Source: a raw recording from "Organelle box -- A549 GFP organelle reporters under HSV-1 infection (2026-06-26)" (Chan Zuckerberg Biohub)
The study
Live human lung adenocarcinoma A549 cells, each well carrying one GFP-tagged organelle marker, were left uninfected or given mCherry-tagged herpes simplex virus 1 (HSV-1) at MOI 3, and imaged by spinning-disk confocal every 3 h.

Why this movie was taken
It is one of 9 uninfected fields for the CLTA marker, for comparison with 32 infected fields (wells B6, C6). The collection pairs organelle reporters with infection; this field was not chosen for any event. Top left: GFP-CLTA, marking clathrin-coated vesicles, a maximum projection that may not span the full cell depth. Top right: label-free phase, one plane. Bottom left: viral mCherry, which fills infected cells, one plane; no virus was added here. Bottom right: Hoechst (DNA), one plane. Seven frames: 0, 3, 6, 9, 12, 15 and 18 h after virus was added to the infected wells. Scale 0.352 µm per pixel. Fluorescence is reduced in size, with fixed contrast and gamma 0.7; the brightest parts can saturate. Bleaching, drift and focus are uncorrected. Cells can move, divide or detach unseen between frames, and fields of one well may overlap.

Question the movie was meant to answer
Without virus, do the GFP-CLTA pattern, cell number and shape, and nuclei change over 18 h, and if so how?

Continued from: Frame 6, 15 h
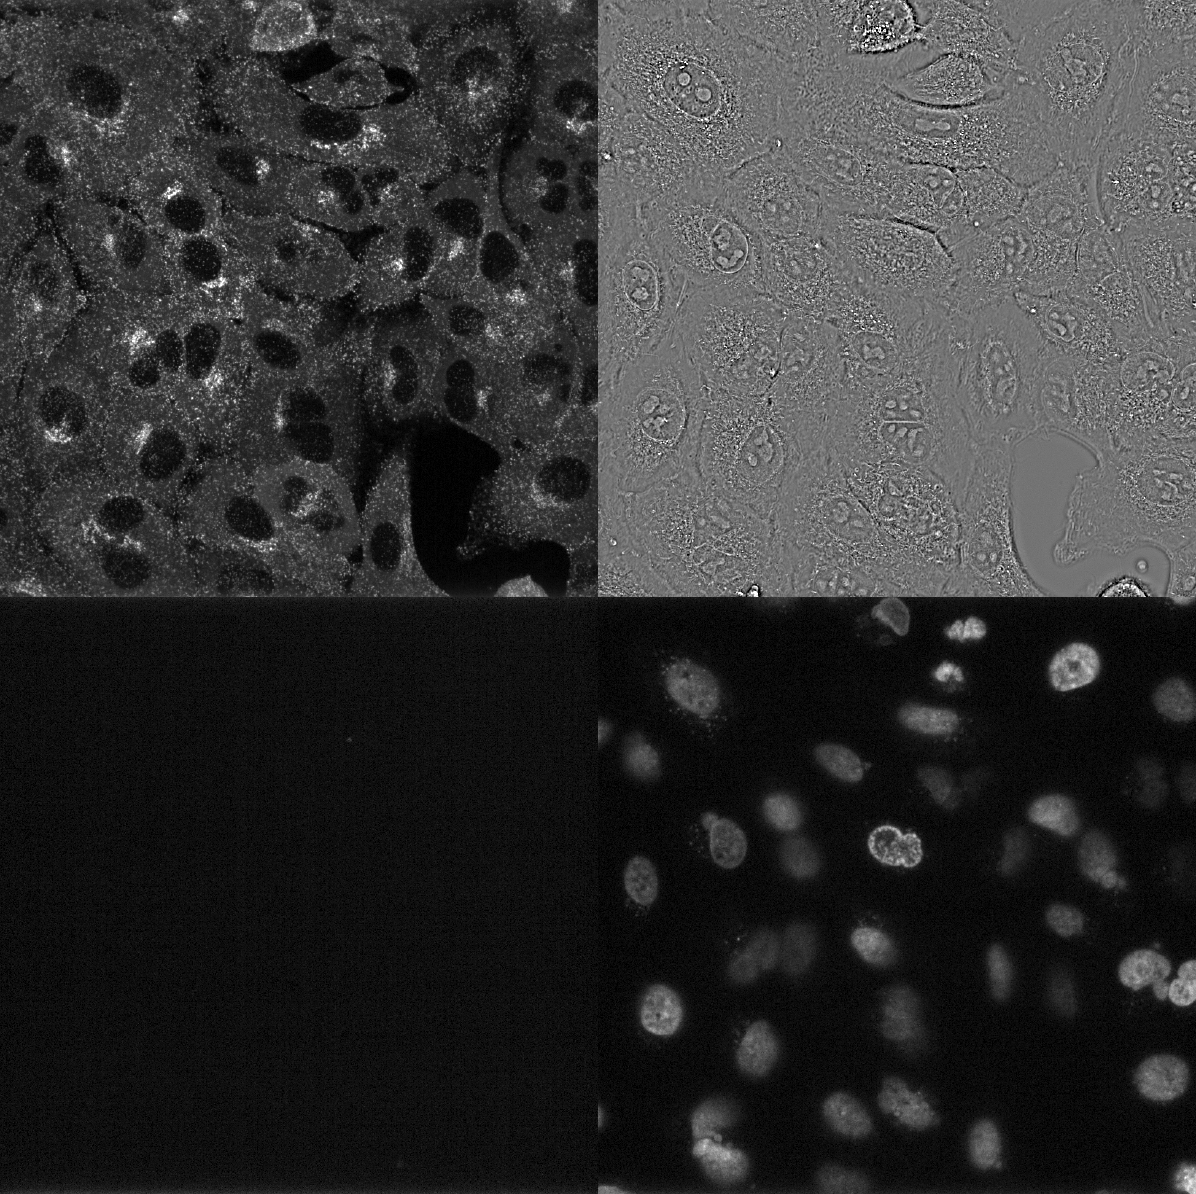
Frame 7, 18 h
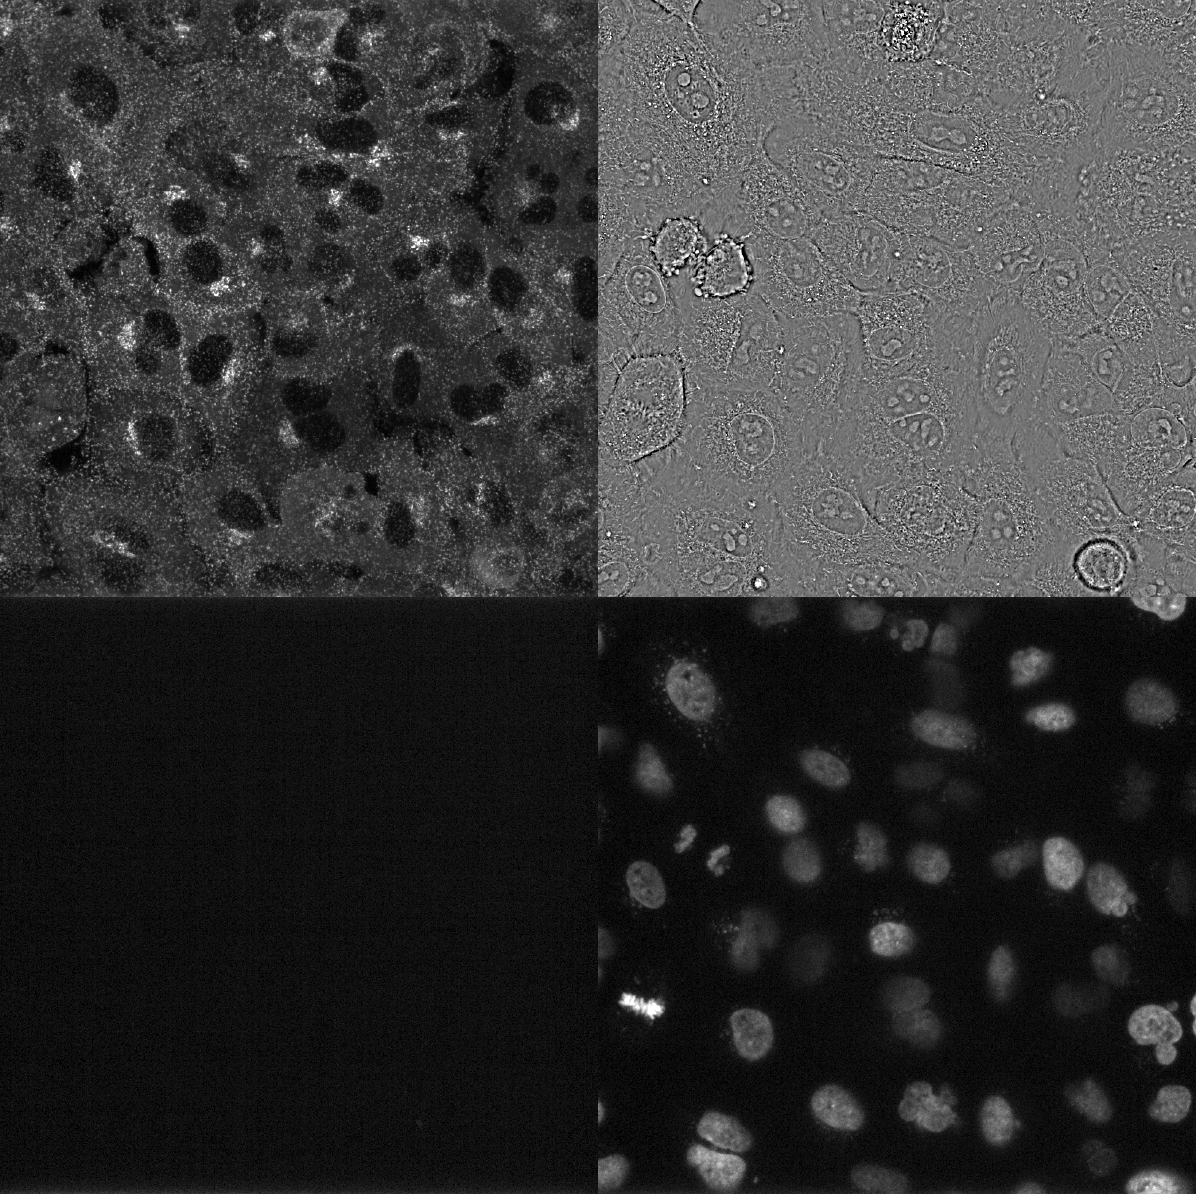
The cells have closed the visible open ground while division continues. The last channel is covered, and neighbours now meet where the lower front advanced.

Two mitotic stages are caught directly. At the left edge, an interphase cell has rounded around a bright metaphase plate; its juxtanuclear GFP-CLTA cluster is gone, consistent with mitotic Golgi dispersal. Besides scattered spots, diffuse GFP-CLTA is roughly a quarter to a half stronger just either side of the plate than beyond the plate's ends. Clathrin is known to associate with the mitotic spindle [PMC2518958], so this may be a spindle pool, though greater cell thickness there could contribute. Above it, the cell whose nucleus carried a bud at 15 h is now two contracted, blebbing bodies, each with a condensed chromosome bar, fitting late anaphase or telophase with cytokinesis. That nuclear irregularity did not prevent chromosome separation.

The central lobed nucleus is replaced by two decondensed nuclei, supporting prophase and arguing against apoptosis. The large upper-right nucleus also appears to have divided. One spherical cell near the lower edge has dim DNA and cannot be classed as dividing or dying.

Without virus, these cells crowd, change shape and divide over 18 h, but interphase cells retain both clathrin pools. Viral mCherry stays absent, so rounding or cluster loss alone does not indicate infection.

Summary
In these uninfected A549 cells, clathrin coats assemble at the plasma membrane, trans-Golgi network and endosomes and are dismantled within minutes, so each frame shows a steady state. Interphase cells keep scattered GFP-CLTA puncta and a juxtanuclear cluster from 0 to 18 h. The cells first spread and migrate into open ground: cell-free area falls from about 31% to 13% by 6 h while nuclei stay near 31 to 33, with one probable division by 3 h. Division then adds more to coverage: one cell is in metaphase at 9 h, several probable daughter pairs appear by 9 and 15 h, and metaphase and late anaphase or telophase cells are caught at 18 h. Mitotic cells lose the clathrin cluster, probably as the Golgi disperses, and two probable daughters already have compact clusters at 9 h. At 18 h, diffuse GFP-CLTA flanks the metaphase plate, possibly a spindle pool. The front advances from both sides, leaves a channel at 15 h and closes it by 18 h. The prophase-like nucleus at 15 h has been replaced by two nuclei at 18 h, which favours division over apoptosis.

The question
The movie answers this partly. Without virus, the two-pool GFP-CLTA pattern persists in interphase cells (all frames), and the cluster disperses during mitosis (9 and 18 h). Nuclei rise from roughly 30 to roughly 55, through division and probably immigration, although blurred and edge-cut nuclei make the counts approximate; two other fields of this well also rise, but fields may overlap. Cells go from a loose sheet to a crowded one, rounding when they divide. Nuclei change mainly with the cell cycle. Puncta density shows no trend, at 6.5 to 8.6 per 100 µm². Bright cluster area per nucleus falls from about 46 to 19 µm², and also falls in the other two fields, so crowding into smaller cells may contribute; focus and bleaching still prevent measurement of coat abundance. No death is clear, though one rounded cell with dim DNA at 18 h is unclassified. Three-hour gaps hide division timing, and one field cannot represent the well.

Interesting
1. A nucleus with sharp chromatin rims often precedes division: the large central nucleus and one at the lower edge at 6 h, two at 12 h and two at 15 h are each replaced by pairs three hours later. This may mark late G2 or prophase. Confidence is moderate, because crisp focus also sharpens rims and the large upper-left nucleus was bright and rimmed at 0 h yet never visibly divided. Test with a FUCCI reporter and frequent z-stacks.

2. Nuclear irregularity has different outcomes. A lobed nucleus and a budded one apparently divide by 18 h, while a strongly fragmented nucleus in the lower cluster persists; its cell draws in at 3 h but respreads. It may be polyploid and arrested. Persistence is fairly certain; arrest is a guess. Test with H2B lineage imaging, EdU, p21 staining and chromosome counts.

3. Hoechst-positive specks surround the upper-left nucleus from 0 to 18 h. They could be mitochondrial DNA, dye in lysosomes, cytoplasmic DNA or mycoplasma. The specks are clear; their identity is unknown. Test with TFAM and LAMP1 co-staining, DNase treatment of fixed, permeabilized cells and mycoplasma PCR.

